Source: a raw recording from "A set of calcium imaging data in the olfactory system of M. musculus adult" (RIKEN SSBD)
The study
In vivo two-photon GCaMP imaging of sensory neuron cell bodies, their axon terminals in olfactory bulb glomeruli, and mitral/tufted cells in adult mice, comparing activity during nasal airflow (natural breathing, artificial sniffing or continuous flow) and during odors at several dilutions.

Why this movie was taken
It is one recording of that collection, not chosen for what it shows. A living, tracheotomized mouse gets guaiacol (1:1000, from the file name), with artificial sniffing at one cycle per 0.6 s (inferred). GCaMP3 (brighter when calcium rises) is in mitral/tufted cells, inferred to be their dendrites in glomeruli. Both panels show the same 509 x 509 µm field. Left: fluorescence, fixed contrast. Right: dF/F against the mean of 48-53 s: black no change, red +30%, yellow +80%, white +150% or more, blue -25%, cyan -50%. 88 frames, 0.429 s apart, cover 39.9-77.3 s of an 81 s recording. Odor onset is not recorded; about 55 s is inferred from other trials of the series; offset is unknown. Frames are 3-frame running means and dF/F is blurred (4 µm); there is no motion or bleaching correction. Sniffs cannot be resolved; fast flicker or banding may be aliasing.

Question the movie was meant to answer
Does calcium in mitral/tufted cells change around the odor period, and if so where, in which direction and for how long?

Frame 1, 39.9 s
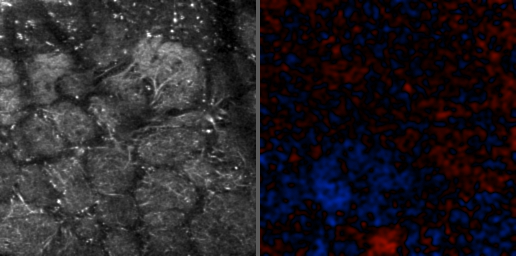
Each rounded territory here is probably a glomerulus, where sensory axons expressing one odorant receptor contact the apical tufts of their own small group of mitral and tufted cells. GCaMP3 is in those output neurons, so the mottled glow is probably dendritic tuft, and the thick processes branching into the largest, brightest glomerulus look like primary dendrites arriving from deeper layers. The dark gaps between are unlabelled periglomerular cells, other tissue and probably vessels. Resting brightness reflects expression and focus as well as calcium.

Normally, receptor axons release glutamate, the tufts depolarize and calcium enters, while periglomerular and other interneurons restrain them. Airflow alone can drive this circuit, because some receptor neurons respond to mechanical force. In this tracheotomized mouse the pump sets nasal airflow, so guaiacol will test which glomeruli add to, or fall below, that ongoing activity.

The inferred odor onset is still about 15 s away, yet the bulb is not uniform. A patch of adjoining glomeruli sits modestly below its 48-53 s level, strongest in one streaked with bright dendrites, while a nearby glomerulus at the field edge sits slightly above. This probably reflects wandering sniff-driven or spontaneous activity, although slight tissue movement or sniff aliasing could contribute. The fine speckle elsewhere is mostly noise.

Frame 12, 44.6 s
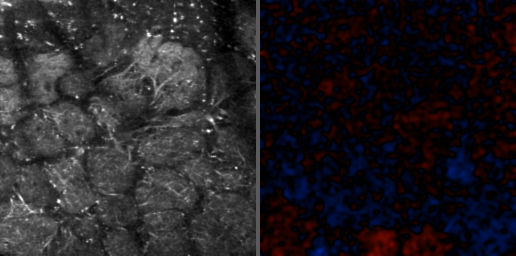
The bulb is still at rest before odor, and its output neurons show small, reversible calcium swings but no lasting response. The tufts in the streaked glomerulus and its neighbours regain their reference level within about a second, rise slightly above it, then dip and recover again more weakly, ending a little low. So the depression in the first note was a passing fluctuation, not a steady inhibited state.

Adjoining glomeruli often swing together, which would fit shared airflow drive or local inhibition by interneurons. However, sniffs sampled this slowly can appear as a false rhythm of about 1.5 s, so the timing cannot be read as the neurons' own.

The edge glomerulus that began high fades and returns, now joined by a neighbour, whereas a corner territory stays mildly low for much of the interval. These slower differences may be ongoing activity or slight focus drift. A guaiacol response will have to be stronger or longer-lasting than this background to be convincing.

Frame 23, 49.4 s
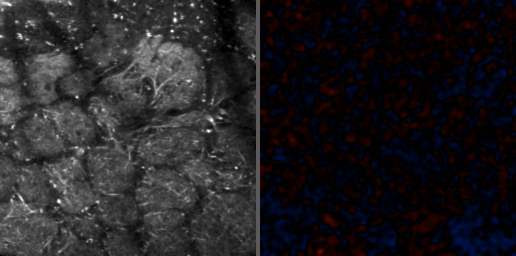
The bulb is still at rest, and its output neurons keep making small calcium swings that cancel out instead of building up. Tufts in two edge glomeruli and the far corner territory start modestly above reference and fade by about 47.6 s. A small territory at the end of the glomerulus below the dendrite bundle starts low, near -6%, and recovers within about two seconds, as does a weaker dip beside the streaked glomerulus. Many glomeruli then dip slightly together before returning close to reference. The opposite corner territory, low earlier, nearly recovers and then dips again, so its depression is not fixed.

Neighbouring glomeruli can differ in sign, which argues against a purely uniform brightness change and probably reflects separate receptor input and local inhibition. The broad dip could instead be shared airflow drive, sniff aliasing or a slight focus shift. A weak rise along the dendrite bundle below the largest glomerulus is similarly ambiguous. The final quiet is partly built in, because the reference window begins at 48 s.

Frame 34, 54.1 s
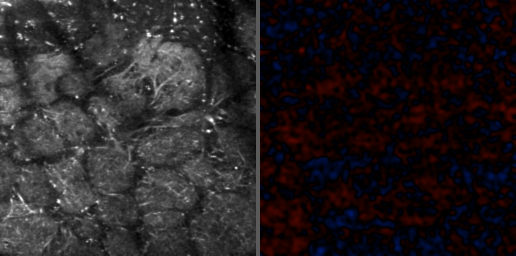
The bulb shows no clear odor response yet. Its output neurons are still making weak calcium swings, spread over several glomeruli in turn. Tufts in the streaked glomerulus rise slightly near 51.1 s and fall below reference with their neighbours near 52.4 s. Its upper part then sinks alone, to about -7% at 53.7 s, as a compact patch that has only partly recovered by 54.1 s. Meanwhile the glomerulus beneath the dendrite bundle and an adjoining one rise modestly near 52.4 s, then fade, and one corner territory moves from low to slightly high and back. This lack of synchrony fits separate receptor input and local inhibition better than one global brightness shift.

The other corner glomerulus, beside the streaked one, moves the opposite way: low until about 50.6 s, it is mildly raised, near +5%, at 53.2 s and still about +4% at 54.1 s. That is probably ongoing drive, though an early odor effect cannot be excluded because onset is only inferred.

By 54.1 s, weak gains and losses form bands that cut across glomerular borders, even splitting the streaked glomerulus. Fast sniff-driven changes or tissue movement during the scan would explain that better than glomerulus-specific activation.

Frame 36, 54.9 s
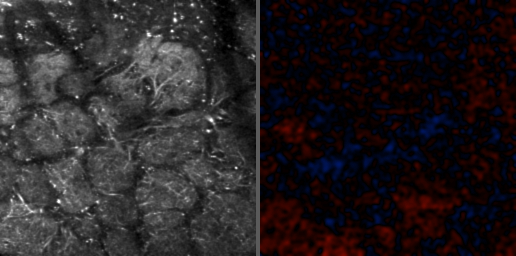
The bulb's output neurons are now becoming more active in a few glomeruli, possibly the first edge of an odor response, though still within the range of earlier swings. Tufts in the corner glomerulus beside the streaked one, only partly raised at 54.1 s, strengthen at 54.5 s and stay up at 54.9 s. A second rise, absent as a clear patch at first, appears in the lower part of another dendrite-rich glomerulus and the small one beneath it. All remain well below +30%.

Meanwhile, tufts in the upper streaked glomerulus stay low, and the weak depression spreads toward the glomerulus below the dendrite bundle. Interneurons driven by active glomeruli could be suppressing neighbours, but this low band again crosses borders, so sniff aliasing or movement is as likely.

The corner's persistence slightly favours real drive over flicker. Because each frame averages three, activity from just after 54.9 s also contributes; only continued growth would implicate guaiacol.

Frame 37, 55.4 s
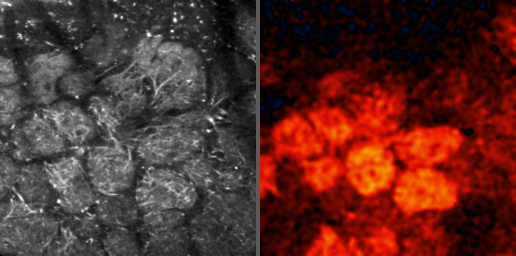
The bulb's output neurons have launched a strong, glomerulus-specific response, almost certainly to guaiacol. Tufts in several adjoining glomeruli jump past +30% within one frame step. The round glomerulus beside the streaked one and its dendrite-rich neighbour rise almost together, to about +45%, followed by the one below the dendrite bundle at about +35%. The rise fills rounded territories and spares the gaps between them, unlike the earlier cross-border bands. Receptor axons are probably releasing glutamate there, depolarizing tufts and opening calcium channels.

The response is selective. The largest, brightest glomerulus rises only by about 4%, and some nearby edge glomeruli barely change, so resting brightness did not predict response. A faint wider haze could be weaker activation or out-of-focus light.

The corner glomerulus, the early candidate, did not grow, so its rise was probably background. The recently depressed upper streaked glomerulus is now active. Because the three-frame mean at 54.9 s already reached forward but stayed quiet, most calcium entry probably came just after 55.4 s, and the true rise is steeper and larger than shown.

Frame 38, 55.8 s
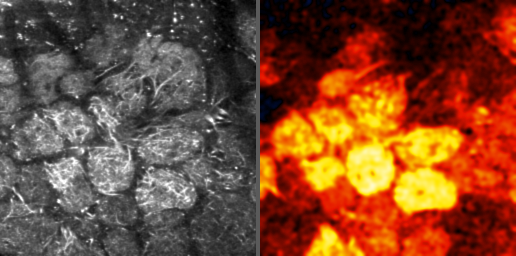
The guaiacol response is still climbing, mainly in the glomeruli that started it. Tufts in the round leader roughly double their rise, from about +45% to about +100%, and its main partners reach about +75-95%. An abrupt calcium step smeared by the three-frame mean would climb much like this, so steady recruitment need not be invoked.

Thin processes outside the tufts also brighten, including a straight one beside a newly active small glomerulus. These look like primary dendrites, where calcium probably enters as depolarization or spikes spread from the tuft.

Selectivity sharpens: the largest glomerulus stays weak, near +8%, while the dendrite-rich tuft abutting it responds strongly, so these probably receive different receptor axons. The corner candidate climbs only to about +13%, and no glomerulus is suppressed beyond a few percent. The streaked territory responds strongly above but weakly below, so it is probably two glomeruli; the split noted at 54.1 s need not have crossed a border.

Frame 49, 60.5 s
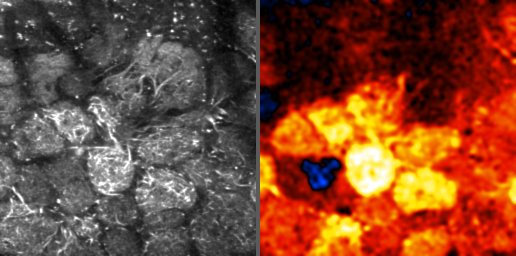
The guaiacol response is splitting into sustained, transient and reversing glomeruli. Tufts in the round leader reach about +140% by 56.7 s and slip only to about +125%, while most strong partners peak around then and lose a fifth to a half of their rise. The small glomerulus with the straight process also peaks, but both have lost most of their signal by 58.0 s.

The upper streaked glomerulus goes further: from roughly +110% at 56.7 s it collapses within about 1.5 s, touches reference at 58.8 s and is about 10-15% below it by 60.5 s. Its bright streaks fade too, while neighbouring tufts stay sharp and active, so focus drift is unlikely; two repeat trials with guaiacol show the same reversal. Simple loss of input should return it to rest. The undershoot suggests interneurons recruited by the odor are inhibiting it, or that its ongoing airflow drive has been lost. Its lower part stays raised near +20%, supporting two glomeruli.

Tufts in one territory near the lower edge are recruited later, rising gradually from about +30% at 55.8 s to +100%, beside another that switched on promptly. A small edge territory stays mildly low throughout, near -4%.

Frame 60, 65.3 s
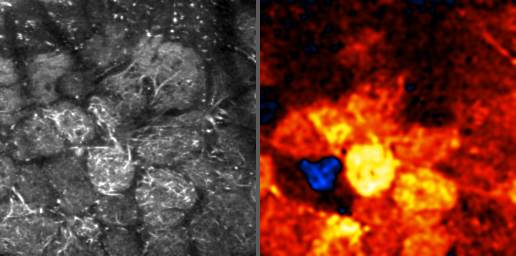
The bulb has settled into a slowly waning response, with the same output neurons mostly excited or suppressed as before. Tufts in the round leader slip from about +125% to +100%, while the glomerulus below the dendrite bundle and the leftmost responder lose over a third of their rise. Small rises and dips about 1.5 s apart ride on this decline, as expected from sniff aliasing. Receptor adaptation probably contributes, since habituation of bulb responses after a long odor has been traced to the receptor neurons [PMC4585128]; presynaptic inhibition of axon terminals or a falling odor concentration may add to it.

A purely uniform loss fits poorly, because the lower-edge territory recruited late barely fades. The small glomerulus beneath the dendrite-rich neighbour even gains, from about +20% to +45%, in slow waves peaking near 63.1 and 65.3 s. The upper streaked glomerulus stays suppressed for the whole interval and deepens to roughly -15 to -18%, so its undershoot is not a brief rebound; lasting interneuron inhibition or lost airflow drive remains likely. Its lower neighbour, raised at 60.5 s, sinks to about reference. Because excitation and suppression both persist, odor is probably still present.

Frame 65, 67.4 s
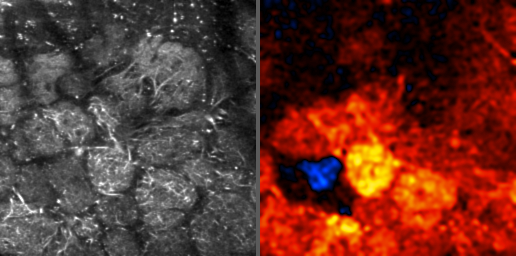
The bulb's output neurons hold their excitation until about 67.0 s, then lose much of it in one step, most likely because the odor ends. Tufts in the round leader stay near +90-100%, then drop to about +70%. The glomerulus below the dendrite bundle falls by about half and almost merges with its surroundings, and the leftmost responder drops too. The dendrite-rich neighbour had already dipped and partly recovered near 66.1 s, in step with the sniff alias, but this drop is larger and shared more widely. Two repeat guaiacol trials lose excitation at the same moment, which points to the stimulus schedule and not to aliasing. Probably receptor axons are releasing less glutamate, letting the tufts repolarize and clear calcium. Because each frame averages three, the true fall may begin just after 67.0 s.

The suppressed upper streaked glomerulus stays near -20%, with low signal spreading slightly along its flank. If odor is ending, its inhibition outlasts the first loss of excitation, or its airflow drive has yet to return. The late lower-edge territory now fades too, from about +100% to +75%, as loss of its receptor input would predict.

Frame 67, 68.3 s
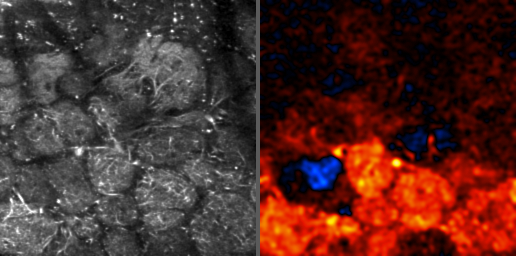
The guaiacol response is breaking up glomerulus by glomerulus, which strengthens the case for odor offset. Tufts in the round leader slip from about +70% to +45%, and the leftmost responders fall most of the way to reference. The glomerulus below the dendrite bundle goes further, from weakly excited to reference or slightly below by 68.3 s. As receptor axons release less glutamate, its tufts probably clear calcium while lingering inhibition or reduced airflow drive carries them past rest.

The fall is not uniform: the dendrite-rich neighbour drops to about +35%, and tufts in both lower corner territories brighten by about 10 points while a lower-edge territory between them falls toward reference. The corner rises recur at the same moment in two repeat trials, so they are a genuine off-response, probably release from odor-driven inhibition or an off-response of their own receptor input.

The upper streaked glomerulus stays near -20%, so its suppression still outlasts its neighbours' excitation. Compact spots flanking the leader brighten as its tuft dims. They do so in the repeat trials too, while the tissue holds still, so they are probably labelled cells or processes whose calcium rises as odor ends.

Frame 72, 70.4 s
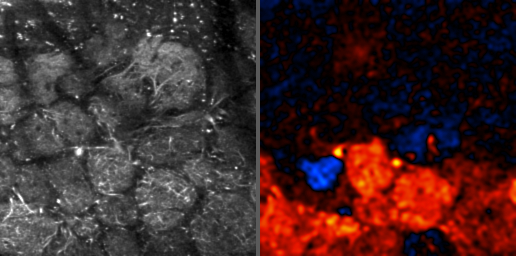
The guaiacol response now lingers instead of collapsing: after the steep loss, tufts in the round leader and its dendrite-rich neighbour hold near +30-40%, drifting down only slightly. GCaMP3 normally follows falling calcium within about a second, so residual odor, slow receptor decay or sustained tuft depolarization probably keeps calcium entering. The small glomerulus beneath the dendrite-rich neighbour rises to about +60% near 69.1 s, then falls back to about +35%. The lower corner territory on that side fades too, so its off-response lasts only about two seconds.

Suppression becomes clearer. The glomerulus below the dendrite bundle settles about 5% below reference by 69.1 s and stays there, so its crossing was no flicker. A thin process within it rises again, to about +35%, while the tuft around it is low; the same process does so in the repeat trials, so it is probably one dendrite escaping inhibition. The upper streaked glomerulus stays near -20% while its flank recovers, confining suppression to the glomerulus. A weak dip beyond the dendrite bundle is probably lost airflow drive or mild inhibition.

The spots beside the leader peak near 69.1 s; one then fades while the other holds, so they are not displaced together by tissue movement.

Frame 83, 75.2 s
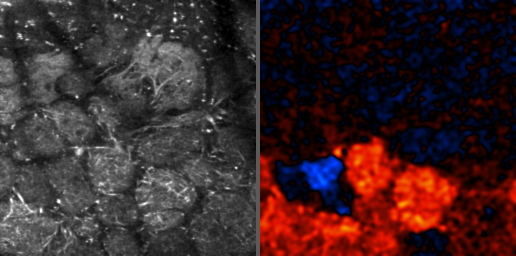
The guaiacol aftermath is now a slow plateau, with one small glomerulus firing again on its own. Tufts in the round leader and its dendrite-rich neighbour stay near +30-40%, barely declining, so residual odor or sustained tuft depolarization remains likelier than slow GCaMP3 decay. The small glomerulus beneath the neighbour climbs from about 71.5 s, holds near +65% until about 74.3 s, then drops to +40% by 75.2 s. That echoes its 69.1 s rise but lasts too long for simple frame flicker. Because its border is respected, its own output neurons probably share a renewed depolarization, through residual receptor input or local recurrent excitation.

Suppression persists. The upper streaked glomerulus holds near -20%, and weak lows re-form on its outer flank, then below it by 75.2 s, so suppression is not strictly confined to it. The glomerulus below the dendrite bundle stays about 4-7% below reference, with no clear recovery, so lingering inhibition or missing airflow drive still holds it down. Its raised thin process fades by about 73 s, probably as that dendrite clears its calcium.

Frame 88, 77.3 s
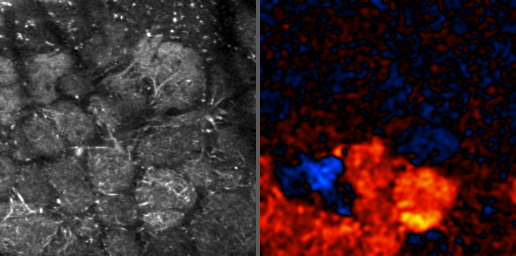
The bulb has not returned to rest when the movie ends, about 22 s after the response began. The small glomerulus beneath the dendrite-rich neighbour fires a third time since the main drop: its tufts jump to about +60% at 76.0 s, peak near +75% and slip by 77.3 s. These bursts, some 3-4 s apart, are slower than the 1.5 s sniff alias. In two repeat trials the same glomerulus also waxes and wanes, but at other times, so the rhythm is not locked to odor delivery. Recurring depolarization is likelier, through residual receptor drive or local excitation among its own output neurons.

Tufts in the round leader dim slightly, while the territory below it rises to nearly match it, blurring their border. The upper streaked glomerulus stays near -20%, so its inhibition or lost airflow drive has lasted over 18 s. The glomerulus below the dendrite bundle stays about 5% below reference.

Guaiacol thus probably raised calcium in some glomeruli and lowered it in others, outlasting the presumed offset. Bleaching or drift explains little of the late lows, because the weakly responding largest glomerulus is back at its reference level.

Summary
Each glomerulus gathers axons from receptor neurons expressing one odorant receptor onto the tufts of its own mitral and tufted cells, while local interneurons restrain that output. From 39.9 to about 54.9 s, these tufts made only weak, reversible calcium swings, mostly within 8%, probably driven by airflow or spontaneous activity, with some sniff aliasing. At 55.4 s a subset of adjoining glomeruli switched on abruptly, almost certainly because guaiacol made their receptor axons release glutamate. The round leader reached about +140% by 56.7 s, whereas the largest, brightest glomerulus gained little more than 10%. The upper streaked glomerulus reached about +110%, then returned to reference by 58.8 s and sank slowly, to about -20% by 68 s. Most other tufts waned slowly until about 67.0 s, then lost much of their signal, most likely as odor ended, while both lower corner territories briefly brightened. The glomerulus below the dendrite bundle went from excited to about 5% below reference. The leader and dendrite-rich neighbour lingered near +30-40%, and the small glomerulus beneath that neighbour waxed and waned from about 63 s until the end.

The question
Yes: output-neuron calcium changes around the presumed odor period, mostly upward and glomerulus by glomerulus. The quiet field at 54.1 s and the filled, bordered territories at 60.5 s show this best. Strong excitation lasts about 12 s in the leading glomeruli, and weaker excitation persists at 77.3 s, after 22 s. Calcium falls in the upper streaked glomerulus from 58.8 s to the end (60.5, 68.3 and 77.3 s), and later, more weakly, below the dendrite bundle. Two repeat guaiacol trials of the same field reproduce the map, the onset, the drop at 67 s and the suppression. Tissue drift is negligible, and the largest glomerulus ends at its reference level, so bleaching cannot explain the lows. How long the effects last is answered only partly: odor timing is unrecorded, there is no odor-free control, and the movie ends before recovery.

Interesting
1. The upper streaked glomerulus falls from about +110% to reference within roughly two seconds, then deepens over about ten more to -20% and stays low. Its own tufts may be inhibited by recruited interneurons, or may have lost airflow drive. In awake mice, suppression of some mitral/tufted glomeruli grows with excitation of others [PMC11908152], and airflow-driven basal activity gives glomeruli a level to fall from [PMC13116878]. I am confident of the reversal, which recurs in both repeats, not of its cause. Trials with airflow stopped, GABA receptors blocked locally, or receptor axons imaged alongside would separate these.

2. The small glomerulus beneath the dendrite-rich neighbour grows stronger in waves, near 63.1, 65.6, 69.1, 73.4 and 76.4 s, most of its strength coming after the main decline. It also waves in the repeats, at other times, so the rhythm is not tied to odor delivery. Its output neurons may share recurrent excitation, or residual odor may drive them. Confidence is moderate. Faster imaging with recorded sniffs, and glutamate imaging of receptor input, would test it.

3. The 67 s drop is unequal: the leader lingers, the glomerulus below the dendrite bundle undershoots, and both lower corner territories brighten for about two seconds, as do spots beside the leader. Receptor inputs may decay at different rates, and some tufts may be released from inhibition. The pattern recurs in both repeats, so I trust it more than its cause; measured odor concentration and blank trials are needed.

